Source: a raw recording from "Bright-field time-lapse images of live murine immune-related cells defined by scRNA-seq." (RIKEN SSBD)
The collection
Single live mouse cells were filmed in bright field, then isolated by an automated cell picker and profiled by single-cell RNA sequencing, which gave each cell its type. One set covers three cell lines (T cell, leukemia, hematopoietic progenitor); the other covers primary peripheral blood mononuclear cells (CD4+ T, CD8+ T and B cells).

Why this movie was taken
It is one of many recordings pairing a label-free movie with a sequencing-defined cell type, and was not chosen for any event. It shows one primary blood B cell. No treatment, stimulus or control is recorded; medium, temperature and substrate are unknown. Nikon Ti2-E inverted microscope, 20x objective, transmitted light, one focal plane. Grey levels are optical contrast and depend on focus; there is no reporter. 30 frames, 1 min apart, 0 to 29 min. The field is a 32 x 32 µm crop, apparently re-centred on the cell in each frame (inferred), so travel across the dish cannot be measured. Any other cell in view is of unknown type. Frames were enlarged 4x, from 0.32 to 0.08 µm per pixel, which adds no real detail; contrast is fixed, with no frames dropped or averaged.

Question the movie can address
Do the cell's outline, size, internal texture or surroundings change over 29 min, and if so, when and how?

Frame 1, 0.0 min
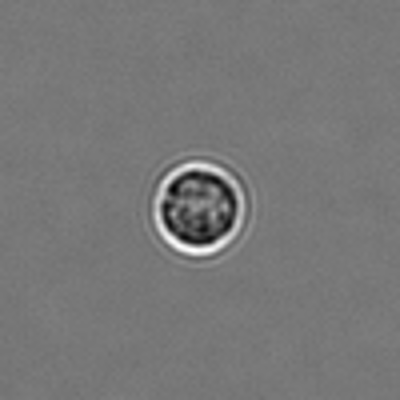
This is a single mouse blood B cell, identified by its transcriptome after filming. In a resting B cell, known from other work, the nucleus fills most of the volume, its condensed chromatin kept largely silent, leaving a thin shell of cytoplasm with a few mitochondria and little ER. Beneath the membrane, cortical actin, tied to the membrane by ezrin-family linkers and tensed by myosin II, holds the cell round, bearing short microvilli too fine to resolve here. Chemokine or antigen-receptor signals, or integrin adhesion, can loosen that cortex locally, letting the cell polarise, crawl or spread. With no stimulus recorded, the movie asks what such a cell does by itself over half an hour, and whether it stays intact.

At the start the B cell is round, unpolarised and alone, about 6–7 µm across, as expected for a small lymphocyte that has not enlarged for division. Its smooth outline shows no lamellipodium, uropod or bleb, so cortical tension is probably even and adhesion weak. The sharp refractile edge suggests an intact membrane holding dense contents, though it also depends on focus. The mottled interior probably mixes clumped chromatin with organelles squeezed around the nucleus; without a label they cannot be told apart. A small break in the dark rim on one flank could be a nuclear indentation or an organelle.

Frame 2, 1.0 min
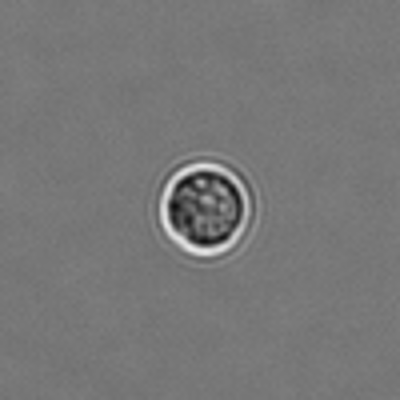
The B cell keeps its round shape and size while its interior is rearranged within a minute: the earlier mottling is replaced by a different pattern of small light and dark patches, with no patch that can be confidently matched to its predecessor. A condensed lymphocyte nucleus is unlikely to remodel its chromatin so completely in this time. More probably the weakly held cell rolled or tilted, bringing another side of the nucleus and its surrounding organelles into the focal plane. Organelle movement in the thin cytoplasm, or a small focus shift, could add to the change.

The break in the dark rim has gone from its earlier site, and a shallow dent, only 0.1–0.2 µm deep, now marks the outline about a fifth of a turn away. If these are one feature, the cell has turned by some 70°; if not, the cortex has yielded slightly there. The interior does not follow such a turn, so any roll was partly out of plane. Nothing protrudes, so there is still no sign of polarisation or spreading.

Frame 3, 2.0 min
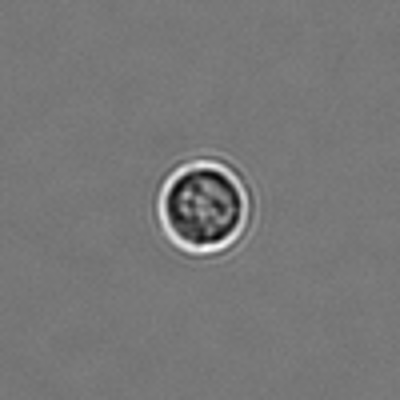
The B cell most likely keeps tumbling while its cortex holds it round. Its diameter is unchanged, but the interior has been replaced again: a short dark bar now lies to one side of a paler centre, and it cannot be traced to any earlier patch. The shallow dent has gone from its flank, and a small notch now interrupts the inner rim about an eighth of a turn further round. If the dent and notch are one feature, the cell has turned. The interior did not simply rotate with it, so some of the turn was probably out of plane.

No motor is needed for this. Brownian motion alone should turn an unattached sphere of this size, in watery medium, by roughly 40° about each axis per minute. A cell held by broad integrin adhesion could not roll so freely. Organelle movement or focus drift remains possible, and there is still no protrusion or bleb.

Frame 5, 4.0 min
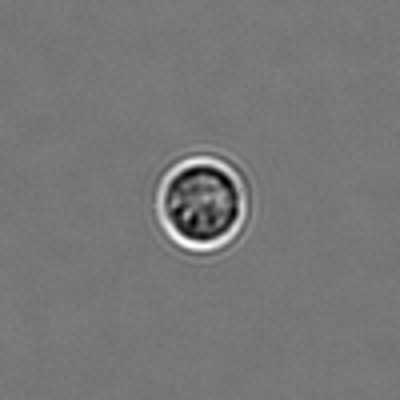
The B cell keeps its round shape and volume while its contents are again reshuffled, so tumbling remains the best explanation. A pale central patch appears at 3 min. By 4 min it has faded, and compact dark bodies flank a small bright spot near one side. They could be clustered mitochondria, a granule or vesicle, or chromatin lumps brought into focus, and the changing focal plane may exaggerate them. One-minute sampling is too coarse to follow any of them from frame to frame.

The notch of 2 min is gone. At 3 min the neighbouring flank looks slightly flattened, but it is nearly smooth again a minute later. If the cortex really yielded there, its actin-myosin tension probably rounded it back; a dent turning out of profile would look the same. The steady diameter gives no hint of osmotic swelling or apoptotic shrinkage. Tiny specks at the rim at 4 min are too faint to call microvilli, and the cell has not polarised or spread.

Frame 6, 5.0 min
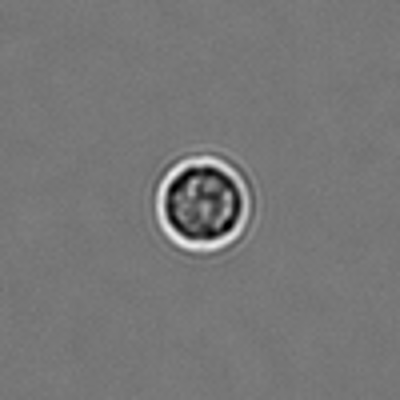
The B cell still looks loosely held and probably keeps turning, because the cluster of compact dark bodies near one side at 4 min has gone and no counterpart appears elsewhere. The interior now has paler patches separated by a short dark bar, with a few bright patches along one flank. Motors can carry single organelles micrometres in a minute, but a whole cluster dispersing while the rest of the interior also changes is better explained by a roll that took it out of the focal plane. A small focus shift could contribute.

A shallow notch now dents the rim at a place that was smooth a minute ago, and the outline beside it is faintly faceted. One lasting dent rolling in and out of profile would explain its coming and going, as would brief, local yielding of the cortex. The diameter is unchanged, so the dent does not reflect measurable shrinkage, and no bleb or leading edge has formed.

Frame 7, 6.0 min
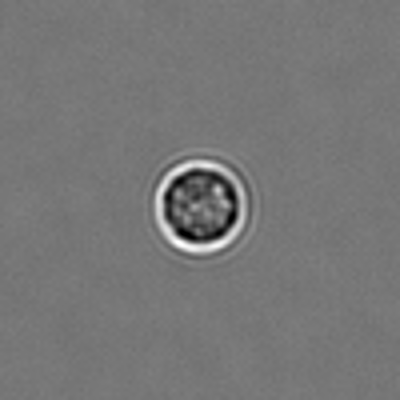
The B cell has a rounder outline again, and its interior may have turned less this minute than before. The pale patches along one flank at 5 min have a possible counterpart: two bright spots now lie on that same flank, slightly shifted around the rim. The centre has still changed, with the short dark bar replaced by finer, scattered light and dark patches. A small roll about an axis near that flank could do both, but so could chance resemblance, organelle movement or a focus shift. If the spots do persist, they could be organelles gathered where the cytoplasm is thickest, perhaps beside a nuclear indentation.

The notch in the rim has almost gone, leaving only faint faceting, so no indentation at one site has lasted or deepened. The diameter is unchanged and nothing protrudes. Cortical tension evidently still dominates the cell's shape, with no sign of polarisation, spreading or loss of volume control.

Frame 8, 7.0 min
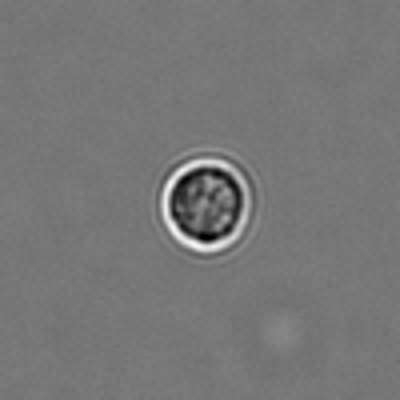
The B cell may turn as a whole in this minute, but its landmarks do not agree on how far or which way. Several of the 6 min features, including the two bright flank spots (now dimmer) and dark lumps near the centre, have possible counterparts about 65–70° further round, and parts of the cell edge fit that turn. The zone between centre and rim, however, fits a turn of about 40° in the opposite direction at least as well, and neither match is closer than unrelated minutes can give by chance. Tilt, a focus change or movement of organelles around the nucleus therefore remains as likely as a turn in the plane. If the cell did turn, Brownian motion or slight fluid drift would suffice, so no active motility is implied.

The outline is now slightly tapered at one pole and flatter beside it, about 3–5% longer than wide. This is perhaps a mild cortical asymmetry or a different profile of an imperfect sphere, too small to call polarisation.

A faint, diffuse spot about 8 µm beyond the cell's edge is newly in view. It is probably an out-of-focus particle, and nothing shows that the cell shed it.

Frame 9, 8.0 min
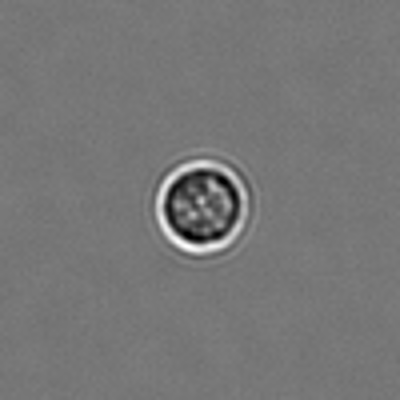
The B cell gives clear evidence that it turns as a whole. A pale patch near the rim, the paired bright spots on one flank, patches near the centre and the texture just under the cortex are all displaced the same way, by about 15–20°. Their agreement from the centre to the cell edge means that nucleus, organelles and cortex probably turned together, which is not what independent organelle transport would give. Sharper bright spots near the centre suggest some tilt or a focus shift as well. A step this small is well within Brownian rotation of an unattached cell. The new central spots could be vesicles, other organelles or gaps between chromatin clumps.

The cell is rounder, so the 7 min asymmetry did not grow into a polarised shape. A slight notch now sits beside the former tapered pole, either a small surface irregularity seen from another angle or local cortical yielding. There is no clear change in size.

The diffuse particle has left the view or focal plane, so it was not stably tethered to the cell.

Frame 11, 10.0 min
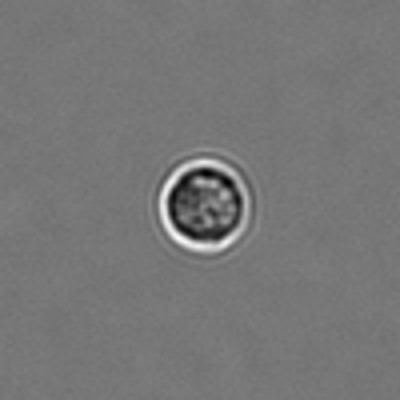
The B cell probably keeps tumbling, now with a possible reversal of direction. In the first minute its pale patches near the rim appear to swing one way, by about 25° if most of the interior is followed and up to 60° if the centre is. In the second, the interior and the cell edge both fit a turn of roughly 55–60° back the other way, the better supported of the two. Random turning fits this better than steady rotation or a sustained drift, but the first step is too uncertain to be sure. Some tilt is likely, and a small focus shift could explain the softer interior at 9 min.

The notch does not follow the first turn: at 9 min a sharper one sits where the earlier notch would have had to move the opposite way. It may be another surface irregularity turned into profile, or brief yielding of the cortex. By 10 min it has softened to slight flattening. The diameter is essentially unchanged and nothing protrudes, so the cell seems neither to be losing volume control nor polarising.

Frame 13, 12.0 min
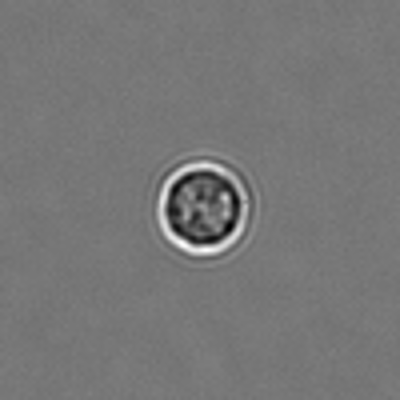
The B cell barely turns in-plane during the first minute. Three bright spots near the rim and a fourth on the adjoining flank keep nearly the same arrangement at 11 min, within about 10°, which random tumbling allows from time to time. The centre still changes, its dark bodies giving way to pale, branching patches, so whole-cell turning is not the full explanation here. A slight tilt, a small focus shift or organelle movement around the nucleus could do it.

By 12 min much of the pattern has changed again. Two bright spots lie along one flank and dark lumps flank a paler centre. The spots could be the earlier pair carried some 70–80° round, or the neighbouring spot left in place while the others tilted out of focus.

The cortex shows small flattenings and a shallow dent that do not persist at one site, plus a tiny speck at the rim too faint to identify. With its diameter unchanged and nothing protruding, the cell remains unpolarised and apparently keeps its volume.

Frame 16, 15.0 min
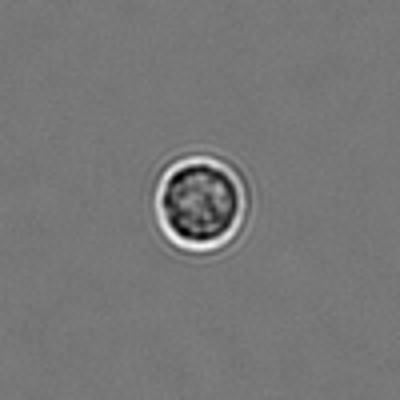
The B cell turns as one body between 14 and 15 min, by about 35–40°, in the closest match between successive minutes so far. Patches near the centre, those midway out and the texture under the cortex all shift together, so nucleus and organelles moved with the cell rather than past one another. The two minutes before are less clear: a pair of bright spots near the rim seems to swing about 30° and then 65–70° the other way, but the rest of the interior does not follow, so tilt or a focus shift probably dominated.

The cortex briefly looks less even. The outline is nearly smooth at 13 min, but at 14 min a low, blunt bulge, only 0.1–0.2 µm high, stands beside a shallow dent, with thick dark rim beneath. At 15 min a dent with a gap in the dark rim lies about 35° further round, where the turn would have carried the earlier one. This favours a real surface irregularity lasting at least a minute over brief cortical yielding. No bleb, lamellipodium or sustained elongation develops, and the diameter shows no clear change, so the cell remains apparently intact and unpolarised.

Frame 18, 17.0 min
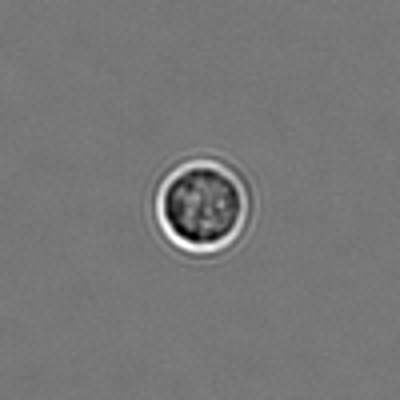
The B cell changes too much in these two minutes for its turning to be followed with confidence. From 15 to 16 min a bright patch stays on the same flank beside a second patch, as if the cell had barely turned. The cell edge and the zone just beneath it fit a turn of about 55° better, opposite in direction to the turn of the minute before, but no closer than chance could give. By 17 min a single compact spot lies about 35° round from the bright patch. It could be an organelle or a gap between chromatin clumps. The centre changes too, so tilt or a focus shift is also likely.

At 16 min a narrow notch dents the cortex, with a pale gap in the dark rim beneath it; within a minute the rim has closed. It may be the dent and rim gap of 15 min carried about 55° round, a surface fold or nuclear indentation passing through profile. Brief cortical yielding would look similar.

The thick dark rim stays on the same side throughout, although the interior changes. It may therefore be partly optical, making it a weaker landmark for turns. The diameter is steady and nothing protrudes, so the cell is still apparently intact and unpolarised.

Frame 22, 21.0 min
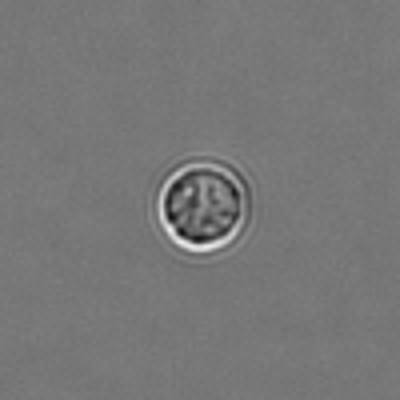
The B cell probably rolls, turns and then pauses, as expected of a loosely held cell tumbling at random. The interior is replaced from 17 to 18 min. From 18 to 19 min much of it changes again, but patches at several depths fit a turn of about 50°, and a low bulge of the edge shifts by a similar angle, so part of the change may be in-plane turning. Between 19 and 20 min a pale crescent under the rim, its dark inner border and a dark spot in a pale surround on the neighbouring flank all keep nearly the same positions. The crescent could be cytoplasm beside a nuclear indentation. Finer central patches still change, so slight tilt or organelle movement continues.

By 21 min these landmarks are gone and both halo and dark rim are thinner. A focus shift probably contributes, supporting a partly optical origin for the thick rim. The cell body keeps its diameter, so this is not shrinkage. A shallow dent marks one flank, but nothing protrudes, and the cell remains unpolarised.

A faint blurred particle at 18–19 min moves several micrometres relative to the cell, then disappears, probably drifting independently.

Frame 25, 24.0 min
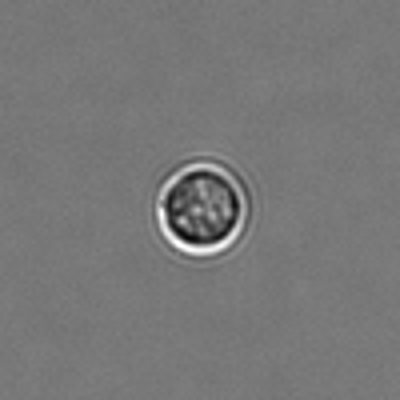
The B cell probably keeps rolling through all three minutes. Its interior is replaced from 21 to 22 min, when a bright, curved patch lies under a thick dark stretch of rim, and again by 23 min, when dark lumps gather along the opposite flank. By 24 min the pattern has changed as completely as before. A pale patch near one pole and a bright spot near the centre have possible counterparts, the latter displaced by roughly 0.7 µm, but the rest of the cell does not follow, so chance resemblance is as likely as a small tilt or organelle transport. Other bright spots appear and the dark lumps fade, so focus may also contribute.

The halo and dark rim thicken again after 21 min without a clear change in cell diameter, though not quite to their earlier strength, so their thinning was probably mostly optical.

The flattened places at 21 min have smoothed out by 22 min. At 24 min, a tiny break interrupts the halo on one flank, perhaps a surface fold or an attached speck. The cortex otherwise holds the cell round, with no bleb or leading edge.

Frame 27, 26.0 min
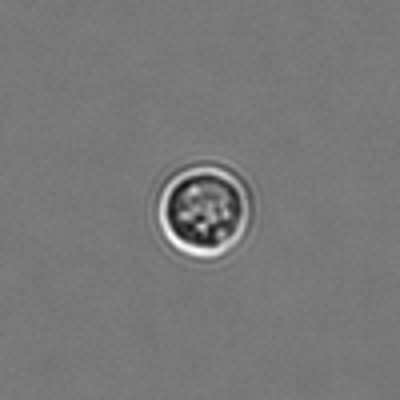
The B cell probably rolls from 24 to 25 min, then tilts less. Its interior is first replaced by pale, branching patches around dark bars, with a small bright spot among dark lumps near one pole. By 26 min that pole still holds dark lumps, and a similar bright spot lies roughly 0.5 µm further inward, as a small tilt would carry it; organelle transport could do the same. A second bright spot now sits under a gap in the dark rim. These could be vesicles, or pale cytoplasm between organelles or beside a nuclear indentation.

At 25 min the cortex at this pole forms a low, blunt bulge between two shallow dents. A minute later one dent has smoothed, but the other stays at nearly the same site, beside the second spot. It may be a real surface irregularity or a brief local cortical yielding. The halo break of 24 min has gone, so it was not a lasting feature in profile. The diameter is steady, and the bulge has not grown into a bleb or leading edge.

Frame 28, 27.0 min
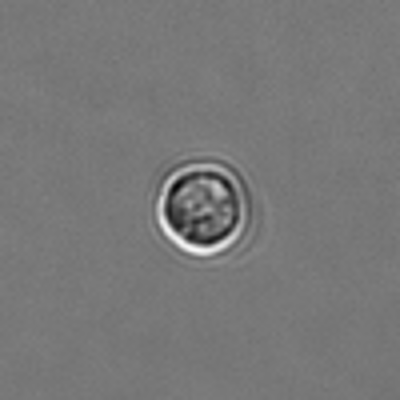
The B cell probably turns as one body by roughly 70–75° in this minute, because landmarks at several depths move alike. The pale spot under the rim gap, two other pale patches and a small dark body near the centre all have counterparts displaced by a similar angle in the same direction. Brightness and fine texture change too, so some tilt or a focus shift accompanies the turn. It is large but plausible for Brownian rotation, and slight fluid drift could help.

The shallow dent appears to travel with its pale spot, now as a flattened edge with a break in the dark rim. This favours a real surface irregularity lasting at least two minutes, perhaps overlying a nuclear indentation, over a brief cortical yielding. The brightest halo stays on the same side despite the turn, so that asymmetry is probably optical.

A very faint, smooth arc now stands about 2.5 µm outside the cell on one flank, roughly a quarter of a turn from the dent; it was absent a minute ago. It could be a thin protrusion, an actin-driven veil or a pale membrane bleb, or an out-of-focus particle touching the cell. The dense cell body keeps its diameter.

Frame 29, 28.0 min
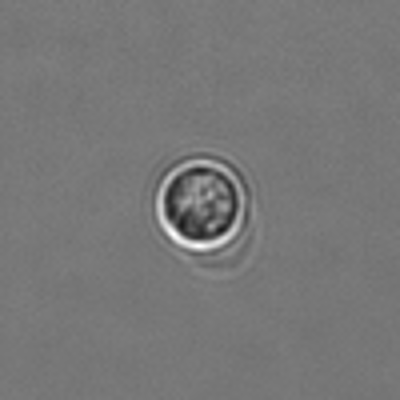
The B cell now shows more plainly that something thin stands out from its surface. The faint arc of 27 min has become a clearer, smooth crescent, reaching 2.5–3 µm beyond the cell edge. It has hardly lengthened, so the structure was already nearly full-sized within a minute of first appearing; it has mainly gained contrast and moved about 35° round the cell. It could be a thin actin-driven veil or lamellipodium sweeping along the edge, or an organelle-free bleb, where cortical tension pushes weakly anchored membrane outward. An out-of-focus particle touching the cell could give a similar arc, though staying beside the cell for a second minute makes a passing particle less likely.

The cell body itself probably tilts, bringing another side into focus: the short dark bar near its centre and most of the pale patches seen at 27 min have no clear counterparts. A break in the dark rim remains on the flattened flank, about a quarter of a turn from the crescent and shifted by perhaps 15°, but the pale spot beneath it has gone, so it is only a tentative landmark. The body is rounder, its diameter is unchanged, and it shows no collapse or measurable shrinkage.

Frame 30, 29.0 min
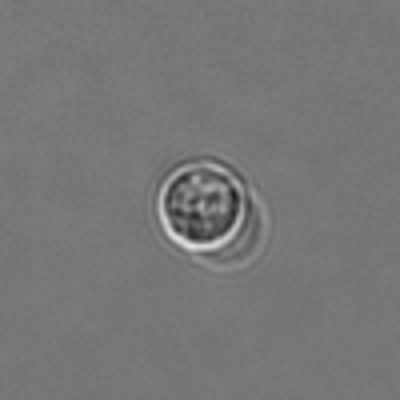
The B cell still carries its broad, pale protrusion, the first lasting change in its outline. The crescent is sharper but no longer than before: it reaches 2.5–3 µm beyond the cell edge, curves smoothly and meets the body at both ends, nearly as wide as the cell itself. Its inside is almost as pale as the medium, so it is thin or holds dilute, organelle-free cytosol. Three frames beside the cell argue against a passing particle, though a faint object stuck to it remains possible.

Two readings fit. Membrane may have come off the cortex and been inflated by pressure as a bleb. Or actin may be pushing out a thin veil or lamellipodium; another blood B cell in this collection makes crescents of the same size that come and go within minutes while it keeps changing shape. Blebs, too, can be leading-edge protrusions as well as signs of death [PMC3989058]. So this may be the start of polarisation or spreading as readily as early injury.

The crescent has swung about 15–20° back round the flank, while the interior is replaced again. Halo and dark rim are now at their weakest, probably mostly from focus, and this may also have sharpened the crescent. The dense body keeps its size, so nothing shows dying or shrinkage.

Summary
A resting B cell is kept round by a tensed actin-myosin cortex linked to its membrane, around a nucleus that fills most of its volume (known from other work). Through 26 min this cell fits that picture: round, 6–7 µm across and unpolarised. Its interior pattern was replaced in most minutes, probably because the loosely held cell tumbled. The best evidence is the shared displacement of structures at several depths: about 35–40° at 14–15 min, 15–20° at 7–8 min and 55–60° the other way at 9–10 min, with quieter intervals at 10–11 and 19–20 min. A turn of 70–75° at 26–27 min, followed by a surface dent as well, is probable; most other minutes cannot be read. Brownian rotation would suffice; focus shifts, tilt and organelle movement probably contributed. Shallow dents and low bulges, only 0.1–0.2 µm, came and went (for example at 5, 14, 16 and 25 min), either as surface irregularities turning through profile or as brief cortical yielding. At 27 min a faint arc appeared outside the cell. By 28–29 min it was a clear, smooth crescent, reaching 2.5–3 µm throughout without measurable growth. It is probably a thin protrusion, either a veil or lamellipodium or a pale membrane bleb; the dense body kept its size.

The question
Partly answered. The outline changes clearly only at the end: the body stays round at 0, 5, 12 and 24 min, and the crescent is first visible at 27 min and plainest at 29. Body diameter stays at 6.0 µm within 1–2%. Total volume would have risen if the crescent is a bleb inflated by water entry, but one focal plane cannot show this. The interior pattern changes throughout, but tumbling, focus and true rearrangement cannot be fully separated at one-minute sampling. Halo and dark rim weaken at 21 min, partly recover, and are weakest at 29 min, probably mostly from focus. Blurred particles passed nearby at 7 and 18–19 min without visible lasting contact. The movie shows when the outline changed, not its cause or outcome, and one untreated cell supports no general claim about B cells.

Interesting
1. A broad, pale crescent appears at nearly full size within a minute and shifts round the flank (about 35° one way, then 15–20° back), while the body keeps its size. Another blood B cell in the same collection makes crescents of similar size that come and go while it keeps changing shape, so this may be a motile cell's veil or the first step of polarisation. A bleb, from cortical detachment, light stress or water entry, remains possible. Moderately sure it is a protrusion; unsure which kind. Test: film longer and faster with membrane and actin labels, an Arp2/3 or myosin inhibitor, and annexin V with propidium iodide, varying light dose and osmolarity.

2. The whole cell seems to turn by unequal, sometimes reversing steps, suggesting little adhesion. Moderately sure it turns; less sure the turns are random, because only some minutes can be matched better than chance. Test: label nucleus and membrane, image in three dimensions every few seconds, and compare fixed cells and ICAM-1-coated dishes.

3. A dent seems to travel with the cell's contents at 14–15 min, and with a pale internal spot at 26–27 min, perhaps a surface fold over a nuclear indentation. Low confidence. At 27–29 min it lay roughly a quarter of a turn from the crescent, so it gives no sign of marking the protrusion's site. Test: image membrane, cortical actin and DNA together, adding a myosin inhibitor to see whether dents depend on tension.

